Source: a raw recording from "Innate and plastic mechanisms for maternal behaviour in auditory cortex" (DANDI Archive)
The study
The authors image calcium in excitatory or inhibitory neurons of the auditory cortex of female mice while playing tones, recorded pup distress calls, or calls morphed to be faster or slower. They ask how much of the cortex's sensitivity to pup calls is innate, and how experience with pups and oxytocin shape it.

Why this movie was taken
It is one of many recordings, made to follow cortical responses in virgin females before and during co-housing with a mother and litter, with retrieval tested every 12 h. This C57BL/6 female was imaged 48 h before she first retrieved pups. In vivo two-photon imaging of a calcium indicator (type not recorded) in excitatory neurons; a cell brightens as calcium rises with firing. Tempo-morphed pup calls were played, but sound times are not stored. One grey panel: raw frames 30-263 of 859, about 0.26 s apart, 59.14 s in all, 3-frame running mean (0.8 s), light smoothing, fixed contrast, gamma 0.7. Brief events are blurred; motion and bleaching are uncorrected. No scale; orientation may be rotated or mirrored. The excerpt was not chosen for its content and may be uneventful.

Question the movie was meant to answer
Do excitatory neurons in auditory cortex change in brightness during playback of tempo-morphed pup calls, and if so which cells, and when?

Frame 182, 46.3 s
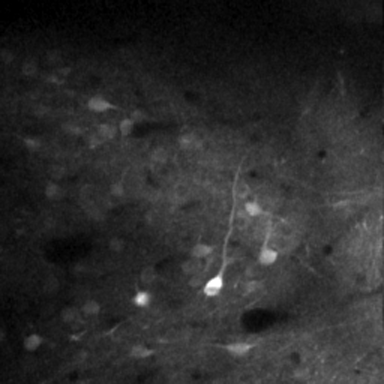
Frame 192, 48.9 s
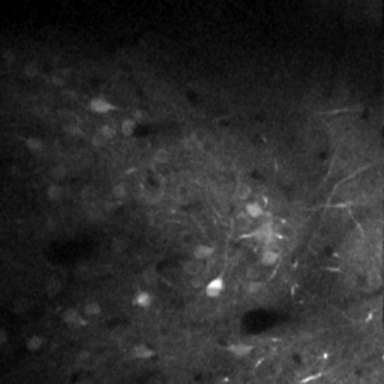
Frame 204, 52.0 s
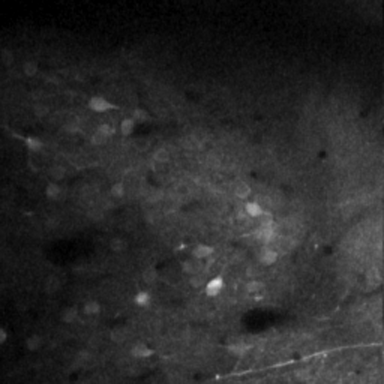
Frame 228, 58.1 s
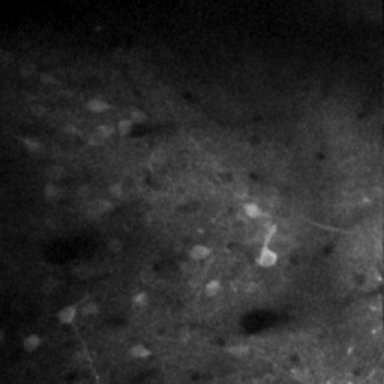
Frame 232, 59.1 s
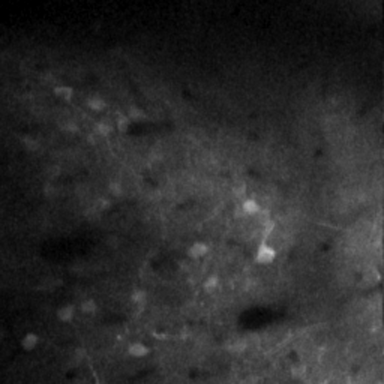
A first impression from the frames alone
A local bright dendritic segment appears about 3 s before somatic firing. Seen: a short thick segment, with a crossing branch and a spot beside the soma, is bright from about 55 s and still bright at 57.3 s while the soma is a dim disc. By 58.1 s soma and a thick dendrite along that same course are bright. Known: NMDA or calcium plateau events can be confined to a dendritic branch. Inference: sustained local input could have preceded the burst. A duration of 2-3 s would be long for one plateau, so repeated events or slow indicator clearance would be needed. A crossing neurite remains at least as likely, and tissue shift from about 57.3 s complicates the reading.

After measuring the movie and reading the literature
Another cell's branch crosses a neuron before firing
A bright streak that seemed to warn of one brain cell's burst most likely belongs to another cell's branch crossing it: the streak lit three times in two clips together with a branch that this cell never lit in five bursts, and only one of the three was followed by a burst.

What could not be tested comes first: there is no z-stack and no view of the parent cell, so depth and ownership are inferred, and sound times are not stored, so no link to pup calls can be examined.

The question is whether a pyramidal neuron shows a local dendritic calcium event seconds before it fires. Near 55 s a short thick segment above the cell and a spot at its edge brighten together, to dF/F 1.4 and 1.7, while the soma keeps dimming. The soma rises about 3.3 s after the segment began. Amplitude is about 25 times trace noise, unclipped, with under 1 px of drift over frames 214-224. A 0.8 s running mean cannot create this. The timing is right.

The place is not. This cell's own apical dendrite, outlined by its bursts at 41 and 45 s, lies 3-5 px from the segment and crosses it near row 236. In the three earlier bursts the segment changes by only 0.03-0.04. Branches, dots and a tree elsewhere brighten with it, so it is not local.

A second clip of the same field, rec_15980710, supplies two more events. Segment and spot light together in 3 of 3 events, with no soma rise during any; segment and soma correlate at -0.20 and 0.00 across the clips. A thin neurite running up and curving right was traced from the main event only. It lights in 3 of 3 segment events and 0 of 5 soma bursts, against displaced copies of the path. This fits the first reader's own refutation: the process continues past the dendrite and does not light selectively with this cell.

Some measurements go the other way. The cell's own apical course also scored above chance in one of three segment events, near where the courses almost meet, and trunk points close to the soma brightened by 0.07-0.37; points above the crossing did not. The spot region rises in soma bursts, probably from the touching soma. A first, point-by-point path test was mostly within chance.

The lead looks like coincidence. One of two fully observed segment events was followed by a burst, the third being cut off; one of three testable main-clip bursts had a segment event before it. A random moment precedes a burst within 14 frames 16% of the time. At 58 s the 'thick dendrite' includes the segment's decaying glow, with no added rise.

Crossing neurites mistaken for local dendritic signals are a recognised pitfall (PMC6974354). The source paper could not be opened. This is one cell in one field; interest is low.

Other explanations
1. Local plateau in this cell's own dendrite driving the burst, 3%. For: overlap near row 236, near-soma trunk points brighten a little in segment events, one burst 3.3 s later. Against: offset course, distant neurite lit 3 of 3 with the segment and 0 of 5 with the soma, flat segment in earlier bursts, and no burst for about 15 s after rec_15980710 event 1.
2. Crossing cell, or the group active with it, excites this cell: causal link about 2%, untestable here. A burst followed 1 of 2 fully observed events; the third is cut off about 3 s after onset. In the main clip a random moment is followed by a burst onset within 14 frames 16% of the time, so one coincidence is unremarkable.
3. Focus or lateral shift, under 1% as sole cause. Drift under 1 px over frames 214-224, smooth rise and decay, 3 repeats, steady soma. Small drift from frame 225 may alter the 58 s picture.
4. Noise, saturation, averaging or excerpting. Peak is about 25 MAD-sd and unclipped. A 0.8 s running mean cannot make a 2.5 s event or a 3.3 s lead; the excerpt hides any later repeats and cut off the third event.

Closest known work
PMC6974354 (opened), nearest: Same, two-photon soma and dendrite calcium in pyramidal cells in vivo; it warns that axons or dendrites of other labelled neurons can be read as local dendritic signals and excludes overlapping regions; 98.6% of dendritic events paired with somatic ones. Differs, layer 5 visual cortex, sparse label, reconstructed cells. What is left as new: only this one example. PMC8815790 (abstract only): neighbouring sources put false transients in a neuron's trace; differs, somatic trace unmixing. PMC9233502 (abstract only): layer 2/3 tuft and basal dendrites in auditory cortex; differs, learning plasticity.

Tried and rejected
- Full multi-part template of the main event in rec_15980710: distant parts did not match (best 0.14); left branch, dots and far tree are probably other cells.
- Hand-placed point path for the upper neurite: mostly within the 95% null point by point; replaced by a whole-path test traced on the main event only.
- Lower-left continuation of the spot: at or below null, not claimed.
- My earlier count of four main-clip bursts 'of which three had no precursor': the first begins at about 0.5 s, so only three are testable and two of them had none.
- rec_15980710 soma rise near frame 131: a bright process crosses the soma, so weak evidence alone.
- rec_15980705: different plane.

